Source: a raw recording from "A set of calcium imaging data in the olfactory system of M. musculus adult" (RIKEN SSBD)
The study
Two-photon GCaMP imaging in living adult mice of olfactory sensory neurons and mitral/tufted (M/T) cell dendrites under controlled nasal airflow and odor. The collection varies airflow rate, odor, dilution, and periodic versus continuous airflow; each movie is one trial.

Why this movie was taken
It is one trial of a concentration series, in a tracheotomized mouse with artificial sniffing (one cycle per 0.6 s, inferred). The indicator is GCaMP3 in M/T cells of the olfactory bulb (dendrites in glomeruli, inferred). Odor: acetophenone 1:8100, inferred from the file label. Stimulus times are not recorded; onset near 55 s is inferred from other trials in the series, and the offset is unknown. Both panels show the same 505 x 24 µm strip, 0.66 µm per displayed pixel. Top: gray fluorescence, fixed contrast, lightly smoothed. Bottom: dF/F against the mean of 48-53 s, 4 µm blur: black no change, red +30%, yellow +80%, white +150% or more, blue -25%, cyan -50%. 198 frames, 0.111 s apart, each the mean of 3 scans, cover 48.0-69.8 s of a 73 s recording. There is no motion or bleaching correction, detector offset is not subtracted, and the fixed scale can clip.

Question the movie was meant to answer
Does fluorescence in this strip change around odor presentation at this dilution, and if so where, when and in which direction?

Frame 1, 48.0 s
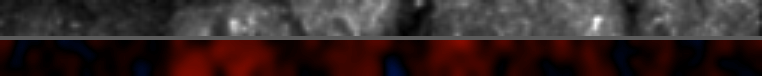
The strip crosses the glomerular layer of the olfactory bulb. In each glomerulus, axons of sensory neurons carrying the same odorant receptor release glutamate onto mitral/tufted (M/T) cell apical tufts, while periglomerular and short-axon cells regulate that transfer. Depolarization lets calcium into the tufts, and GCaMP3, presumably confined to M/T cells, reports it, letting go of calcium with a half-time near 0.13 s at body temperature (PMC4630588). Glomeruli differ in receptor, so dilute acetophenone should excite only those with enough affinity, and inhibition could lower calcium in others. Because the tracheotomy separates breathing from nasal flow, artificial sniffs set when odor reaches the epithelium.

The system is now in its pre-odor state, about 7 s before the inferred onset. GCaMP3-filled neuropil forms several patches of roughly glomerular width, separated by dim gaps that are probably juxtaglomerular cell bodies or vessels; the few brightest spots may be thick dendrites or somata. Calcium is not flat: one patch sits about 10% above its own 48-53 s mean, and two others about 5%. Since this frame belongs to that baseline, the excess is ongoing fluctuation rather than an odor response. It may be spontaneous M/T bursting or drive from airflow, which in other work evokes sensory-axon responses in about half of all glomeruli (PMC13116878); one frame cannot separate these from slow drift or slight tissue movement.

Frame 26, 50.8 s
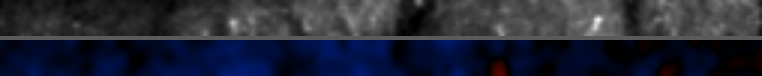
The M/T tufts are still in their pre-odor state, and their calcium is paced by a regular rhythm. In the two neighboring bright patches it crests near 48.6, 49.2, 49.8 and 50.3 s and dips between, by about 7-8% either side of the mean. The 0.6 s interval equals the inferred airflow cycle, so each sniff probably delivers a small volley to both, most likely from mechanosensitive sensory neurons, which in other work drive about half of all glomeruli (PMC13116878). The current frame is a trough of this cycle, so the shared decrease of under about 10% is the gap between volleys rather than inhibition or drift.

The two patches move almost together, the second trailing by about 0.03 s. The large patch beyond the wide dark gap follows less than 0.1 s later and swings by only about 3%, and the far end barely moves, as expected if glomeruli differ in airflow sensitivity. Residual tissue movement at this rhythm is tiny, about 0.05 µm, and is unlikely to explain a swing that fills two glomeruli and spares the rest. Later odor responses should outlast or exceed these swings.

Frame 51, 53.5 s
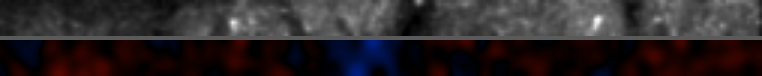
The M/T tufts remain in pre-odor, sniff-paced activity. In the two bright neighboring patches calcium crests at about 51.0, 51.6, 52.2, 52.8 and 53.4 s, reaching 5-10% above baseline, and sinks 7-10% below it in between. The cycle holds at 0.6 s with no slower swing of comparable size, which favors a volley of airflow-driven sensory input on every sniff over spontaneous bursting.

The rhythm is strong in these two glomeruli, weak in the large patch beyond the wide dark gap and nearly absent past the narrow gap. That difference fits receptor-specific airflow sensitivity better than a uniform focal shift. The last crest is uneven: the patch beside the wide gap reaches only about 2% while its partner reaches about 7%, and at 53.5 s the first has already fallen below baseline. Input strength therefore varies slightly from sniff to sniff in each glomerulus. No sustained response has begun, as expected before the inferred onset.

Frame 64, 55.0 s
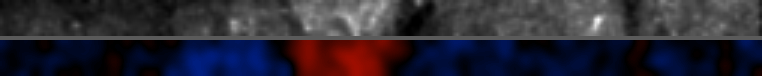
One glomerulus now separates from its neighbor: M/T tufts in the patch beside the wide dark gap rise to about 13% above baseline, more than at any earlier crest, while the adjoining patch is about 9% below its own. Until this cycle they had kept step, both low at 53.8 s, raised at 54.0 s, low at 54.3 s and raised again at 54.5-54.6 s. At 54.9 s both were falling together, then the first reversed within about 0.1 s.

The neighbor's low is no deeper than its ordinary troughs and comes when one is due, so inhibition is not needed to explain it yet. The unusual event is the rise: it comes slightly ahead of the next expected crest and already exceeds it. This could be a stronger airflow volley or the first odor-driven one, and a single point at the uncertain onset cannot decide. Tissue beyond the gap stays slightly below baseline. An odor response should recur or build in this patch.

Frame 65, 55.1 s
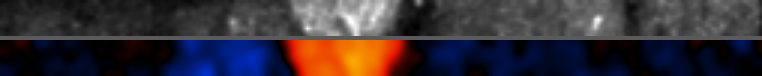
The M/T tufts of one glomerulus are now strongly recruited: in the patch beside the wide dark gap, calcium climbs within about 0.1 s from about 13% to about 50% above baseline, well beyond every earlier swing. Its bright processes intensify in place and its borders stay sharp, which makes local movement or focus an unlikely cause of this rise. The size and timing, close to the inferred onset, favor the first odor-driven input, probably from sensory axons whose receptor binds acetophenone at this dilution. A single unusually strong airflow-driven burst remains possible until the response repeats or persists.

The whole tuft field brightens nearly together, as expected from shared axonal input; in other work, glutamate spillover and electrical coupling also synchronize M/T cells within a glomerulus. The adjoining patch sinks from about 9% to about 13% below baseline just when its own sniff crest should be approaching. Its airflow-driven rise seems to have failed on the same sniff that recruits its partner, the first hint of suppression, though one frame cannot show whether inhibition or weaker input is responsible. Tissue beyond the gap stays slightly below baseline.

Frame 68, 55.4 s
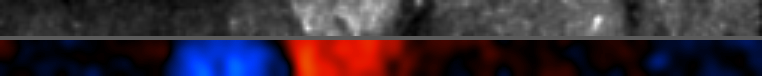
The first large calcium transient in the recruited glomerulus has peaked and is subsiding, while M/T tufts next door are being suppressed. The active patch peaks at about 57% above baseline at 55.2 s, then falls to roughly 26% by 55.4 s, as expected if a brief sniff-timed burst of sensory input ends and calcium is cleared. Another rise about 0.6 s after this one would support that rhythm.

The adjoining patch sinks step by step to about 20-23% below baseline, nearly 30% in its deepest parts, across its whole width and within stable borders. The sniff crest due near 55.2 s never appears, so the tufts have lost an airflow-timed volley as well as average calcium. This favors loss of ongoing M/T drive over movement or focus. Periglomerular or short-axon inhibition driven by odor is a good candidate, but the decline continues while its active partner fades, so the partner need not be the source; reduced sensory drive is also possible. Tissue beyond the gap merely returns to about baseline.

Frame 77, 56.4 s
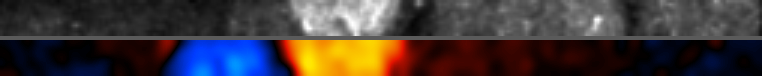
The recruited glomerulus is now driven repeatedly: its M/T calcium climbs from about 26% above baseline at 55.4 s to about 69% at 55.7 s, sinks to about 35% by 56.0-56.1 s, then reaches about 77% at 56.3 s. Peaks near 55.2, 55.7 and 56.3 s match the inferred 0.6 s airflow cycle, so each artificial sniff probably delivers odor and a fresh volley of sensory axon input. This recurrence makes a lone airflow burst unlikely. Calcium never returns to baseline between sniffs, and both later peaks exceed the first, consistent with summation or growing odor drive.

The adjoining glomerulus levels off about 26% below baseline, to about 34% in its deepest parts, and its sniff rhythm, about 7-8% either side of the mean before odor, has nearly vanished. Sustained inhibition through periglomerular or short-axon cells would fit, as would lost input; in other work, M/T suppression usually comes with reduced glutamate in the same glomerulus (PMC8059884). A weak residual rhythm could be hidden, because GCaMP3 binds calcium cooperatively and responds little at low levels. Tissue beyond the wide gap only flickers by about 5%, so the strong responses remain glomerulus-specific.

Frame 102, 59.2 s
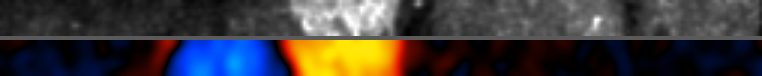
Acetophenone drive is now sustained: the recruited glomerulus's M/T tufts stay well above baseline for nearly 3 s with no sign of adaptation. Their calcium crests at about 83-86% on every sniff, near 56.9, 57.5, 58.1 and 58.7 s, and sinks to about 40-50% between. Equal crests 0.6 s apart mean that each odor-laden sniff still evokes a full volley of sensory input.

The adjoining glomerulus holds about 26% below baseline throughout, with less than about 1% of sniff-timed ripple. Such steadiness points to tonic inhibition or lost input rather than a sniff-by-sniff inhibitory pulse, although the indicator may be near its low-calcium limit; a thin rim on its far side stays slightly raised, perhaps dendrites of another unit.

The large patch beyond the wide gap now pulses too, weakly: about 16% at 57.1 s, 12% at 57.6 s and 7-8% in later cycles. Its crests follow those of the recruited glomerulus by about 0.2 s, compared with less than 0.1 s before odor. This repeated delay favors weak airflow- or odor-driven input at a later sniff phase over chance spontaneous activity. The rhythm stops at the next narrow gap.

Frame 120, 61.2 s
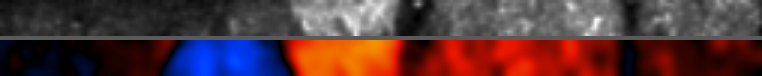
The recruited glomerulus keeps following the sniffs, but its drive is starting to weaken: M/T calcium crests at about 80% at 59.3 and 59.8 s, 76% at 60.5 s and only 63% at 61.1 s, falling to about 40% between. The last crest is lower at the same sniff phase, so a change of phase cannot explain it; adaptation or the first fall in delivered odor could. At 61.2 s calcium is about 50% up.

A second unit is now excited. The large patch beyond the wide gap gives faint rises of about 8-11% near 59.5, 60.1 and 60.7 s, each about 0.2 s after the recruited glomerulus peaks, which supports input at a later sniff phase. Its tufts then jump to about 21%, locally 27%, by 61.2 s. Fine processes brighten in place, and the patch beyond the narrow gap rises by about 6%. Airflow input changed by the end of odor delivery, lower-affinity odor drive or release from inhibition could explain this.

The suppressed glomerulus holds about 26% below baseline until 61.1 s, then eases to about 21% in the last frame. Its suppression therefore starts to lift as its partner weakens.

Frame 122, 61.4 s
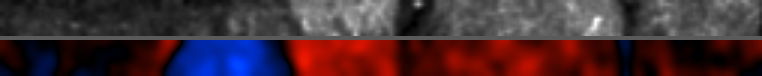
Drive to the recruited glomerulus is falling away: M/T calcium drops from about 50% above baseline to roughly 20% in about 0.2 s, across the whole tuft field and within unchanged borders. This is below the 40% or so reached between recent sniffs, so calcium clearance is probably meeting little new sensory input. The fall comes when a trough of the 0.6 s cycle is expected, so it could be weaker odor delivery, the start of odor offset or one weak sniff. A rebound near 61.7 s would argue against offset.

The large patch beyond the wide gap also slips, from about 21% to 13%, and the patch past the narrow gap fades slightly. Both had just risen, so this may simply be the falling phase of one unusually strong, later-phased volley.

The suppressed glomerulus is already partly released: from about 21% below baseline it eases to about 16% at 61.3 s, then slips to about 18%. This small rise occurs when its partner is losing drive, so the inhibition or lost input begins to change on the same sniff rather than waiting for the partner to fall silent.

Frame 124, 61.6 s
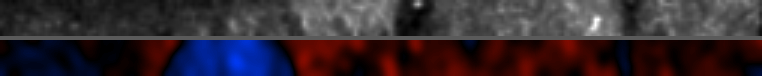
The recruited glomerulus has now lost most of its drive: M/T calcium slides from roughly 20% above baseline to about 6%, with parts of the tuft field back at baseline. The fall slows as it approaches baseline, as expected when calcium is cleared and unbinds from GCaMP3 without a fresh volley of sensory input. With a peak due near 61.7 s, the rise should already be under way, yet calcium is still sinking to its lowest level since the response built up. That favors odor offset or a missed sniff over an ordinary trough, though one more cycle is needed to decide.

The large patch beyond the wide gap fades alongside it to about 6%, consistent with the end of a single volley.

The suppressed glomerulus dips again to about 20% below baseline at 61.5 s, then eases to about 14%. Down and up over about 0.3 s, on a level shallower than during the odor, this may be the first return of its sniff rhythm as inhibition or the loss of input wanes. Recovery is still incomplete while its partner's excitation is almost gone.

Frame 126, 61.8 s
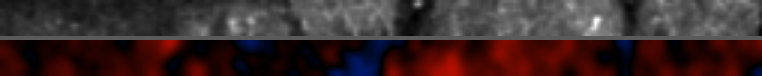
The suppressed glomerulus is now released: calcium in its M/T tufts climbs from about 14% below baseline to about 2% above it in roughly 0.2 s, completing a recovery that began in steps near 61.2 s, after some six seconds of suppression. Its processes brighten in place within unchanged borders, which argues against movement. So rapid a rise suggests that tonic firing has resumed as juxtaglomerular inhibition lifts, or that an airflow-timed volley reaches tufts no longer held down.

The recruited glomerulus misses the peak due near 61.7 s. Its calcium settles around baseline, dipping slightly below beside the wide gap, which strengthens the case for odor offset. Its fall and its neighbor's first easing began within about 0.1 s of each other, so both probably follow withdrawal of odor, with the neighbor needing about half a second longer to recover fully.

The large patch beyond the gap edges back up to about 10%, and the dim tissue on the other side of the released glomerulus also rises by a few percent. Continuing airflow input shared across units could explain this, though spontaneous activity remains possible.

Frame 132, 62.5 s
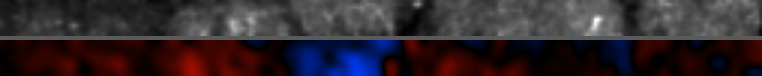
The two glomeruli have now swapped sign. The formerly recruited one undershoots: M/T calcium, already low beside the wide gap at 61.8 s, falls further, and by 62.5 s the tuft field averages about 11% below baseline, with parts at 20%. A ripple of about 3% near 62.2 s is all that remains of its sniff-timed rise, so odor drive has probably ended. Calcium clearance alone would stop at baseline, so the ongoing airflow-evoked activity is probably reduced too. Afterhyperpolarization, lingering juxtaglomerular inhibition, or depressed or adapted sensory input could each do this.

The released glomerulus dips about 6% below baseline at 62.1-62.2 s, then rises to about 9% above at 62.4 s. Highs near 61.9 and 62.4 s are about one airflow cycle apart and are as large as before the odor, so sniff-timed input has returned without clear rebound. Opposite changes in adjoining patches argue against a common focal shift or bleaching.

The large patch beyond the gap relaxes to near baseline, keeping only a weak excess near the gap.

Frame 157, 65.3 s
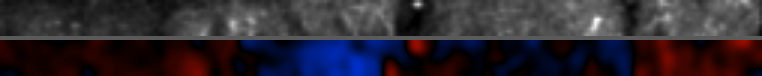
The formerly recruited glomerulus has entered a lasting post-odor depression: its M/T calcium averages about 14-16% below baseline for nearly 3 s. A sniff rhythm does survive on this low level, with crests near 62.8, 63.5, 64.2, 64.7 and 65.3 s, but at about 3% either side of the mean it is well under half its pre-odor size. Slow afterhyperpolarization, lingering juxtaglomerular inhibition or adapted sensory neurons could weaken each airflow volley; in other work, dopamine D2 and GABA-B receptors also reduce release from sensory terminals (PMC7304284). Small fixed excesses at the edges of the wide gap fit a slow tissue shift of about half a micrometer, but this would not readily lower a whole glomerulus.

The released neighbor has fully regained its airflow rhythm: it crests about 7-9% above baseline every 0.6 s and sinks 4-7% below it in between, as before the odor. Its crests now trail those of the depressed glomerulus by about 0.1 s, compared with about 0.03 s before. The patch past the narrow gap rises by 7-9% at 62.9-63.1 s and about 7% at 65.3 s, a slower and less regular change, while the large patch stays near baseline.

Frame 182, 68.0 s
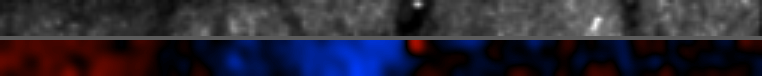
The formerly recruited glomerulus remains depressed, about 6 s after its drive collapsed: its M/T calcium averages about 16% below baseline. The sniff rhythm rides on this level, easing it to about 12% at each crest and deepening it to about 20% in each trough, the lowest near 66.3 s. Airflow input therefore still reaches its tufts on every cycle, but weakly, and the average shows almost no recovery. The surrounding glomeruli show no matching lasting loss, which argues against general bleaching. Lingering inhibition, slow afterhyperpolarization or adapted sensory input remain candidates.

The released neighbor swings through baseline on every sniff, cresting at about 7-11% near 65.4, 66.0, 66.6, 67.1 and 67.8 s and falling to 3-6% below it between. The dim tissue on its other side now joins in: its mean creeps up to about 5-6% above baseline and its crests reach about 10%, trailing the depressed glomerulus by nearly 0.2 s. Slowly growing airflow responsiveness could explain this, though a small depth shift in such dim tissue is possible.

The patch past the narrow gap loses its modest excess and settles near baseline, and the large patch stays there too.

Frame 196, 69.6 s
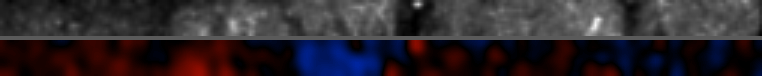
The odor-recruited glomerulus is still depressed nearly 8 s after its drive collapsed, but the loss is now slightly shallower. Its M/T calcium eases to about 9-11% below baseline at 68.3, 68.9 and 69.6 s and deepens to about 17% between, averaging about 13% instead of the earlier 16%. Each crest is the favorable sniff phase; the slightly higher average suggests that recovery has barely begun. The ripple, at about 3-4% either side of the mean, remains about half its pre-odor size, so sniff-evoked input is still weakened.

The released neighbor rises within about 0.1 s of those moments, to about 6-8% above baseline, and falls below it around 68.7 and 69.4 s. The 0.6 s recurrence supports continued airflow drive. Its two halves swing by nearly the same amount, but the half nearer the depressed glomerulus rides several percent lower, so inhibition may linger there, two units may be present, or tissue drift may contribute.

The large patch beyond the gap dips by about 4-5% with these lows, and the dim tissue on the neighbor's other side stays slightly raised, suggesting that airflow input is shared unequally across the strip.

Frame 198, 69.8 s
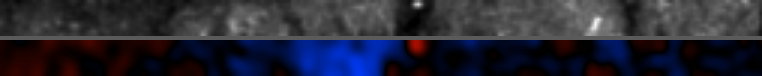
The odor-recruited glomerulus is still depressed as the record ends: its M/T calcium sinks from about 9% to 17% below baseline in about 0.2 s, and the tissue nearest the wide gap loses its brief easing. That easing was therefore mostly a favorable sniff phase, not recovery.

The released neighbor falls too, from about 6% above baseline to about 2% below it. Both halves drop together, the one nearer the depressed glomerulus remaining several percent lower throughout. The next low is due near 70.0 s, so both declines fit the falling phase of the 0.6 s airflow cycle. Falls of this speed recur on nearly every sniff and are compatible with GCaMP3, so tissue movement is not needed to explain them.

Overall, this strip shows odor-period excitation in one glomerulus and suppression in its neighbor; after the inferred offset, depression outlasts excitation in the first for at least 7 s.

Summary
Each glomerulus pools sensory axons carrying one odorant receptor onto mitral/tufted (M/T) tufts, and juxtaglomerular cells regulate that transfer. From 48 to 54.8 s, M/T calcium in two neighboring glomeruli rose and fell together every 0.6 s, by about 7-8% either side of the mean, matching the inferred sniff cycle and probably driven by airflow. At 55.0-55.1 s one was abruptly recruited. Its calcium crested on every sniff, reached about 85% above baseline by 57-58 s and fell to 40-50% between. Crests stayed at 76% or more until 60.5 s, and the last, at 61.1 s, was 63%. From the same first sniff the adjoining glomerulus sank to about 26% below baseline and lost nearly all its rhythm, consistent with inhibition or lost drive. The large patch beyond the wide gap pulsed only weakly, then jumped to about 21% at 61.2 s.

Excitation collapsed between 61.2 and 61.8 s, probably at odor offset. The suppressed neighbor began to recover at 61.2 s, was back at baseline by 61.8 s and resumed full-sized sniff swings. The recruited glomerulus instead sank below baseline, averaging about 13-16% down to 69.8 s, with its sniff rhythm reduced to roughly half or less.

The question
Yes, fluorescence changes, and in both directions. One glomerulus beside the wide gap rises from 55.0-55.1 s (57% at the first crest, later about 85%) until about 61.6 s, then falls below baseline (about 62-69.8 s). Its neighbor is suppressed from 55.1 s until about 61.7 s, easing from 61.2 s. The 48.0 s frame shows one crest of the smaller baseline rhythm. Weak rises elsewhere are not clearly odor-driven.

The movie answers where, when and in which direction clearly, but attribution to acetophenone only partly. In a companion guaiacol trial of the same field the baseline rhythm is alike, but the neighbor is excited, so the odor-period pattern depends on the trial's odor or its concentration. Strong excitation there starts near 55.6 s and begins to decline near 61.2 s, supporting a stimulus that ends near that time in both trials. Onset is still inferred, and each odor was examined in one trial without a blank. Unsubtracted detector offset probably makes the percentages underestimates. Movement at the sniff rhythm is negligible, and a slow drift of about half a micrometer mainly affects patch edges.

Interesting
1. The recruited glomerulus stays depressed for at least 7 s after its drive ends, and its airflow rhythm stays small, without matching loss next door. In the guaiacol trial the neighbor, excited that time, falls about 20% below baseline afterward and loses most of its rhythm, so the depression seems to follow a glomerulus's own excitation; other strongly excited patches there stayed raised, so it is not universal. Afterhyperpolarization, presynaptic inhibition or sensory adaptation could cause it. I am confident of the depression, not its mechanism. Image sensory terminals and M/T tufts together, with GABA-B or D2 receptor blockers.

2. Suppression in the neighbor is steady while its partner pulses, and it removes the airflow rhythm itself. It starts to lift on the same sniff that its partner starts to fail, and completes about half a second later. This suggests tonic inhibition or lost sensory drive; in other work, M/T suppression usually accompanies reduced glutamate (PMC8059884). Confidence in the mechanism is low, partly because GCaMP3 responds little at low calcium. Image glutamate and calcium in the same glomerulus, or silence periglomerular and short-axon cells.

3. The large patch's weak crests trailed those of the recruited glomerulus by about 0.2 s throughout the odor period, against less than 0.1 s before it, suggesting glomerulus-specific sniff phases. Its jump at 61.2 s also appears in the guaiacol trial, so it may mark a change in delivery or airflow at offset rather than acetophenone itself. Confidence is moderate for the delay and low for its cause. Record faster with a logged airflow signal, and compare odor, blank and continuous-flow trials.

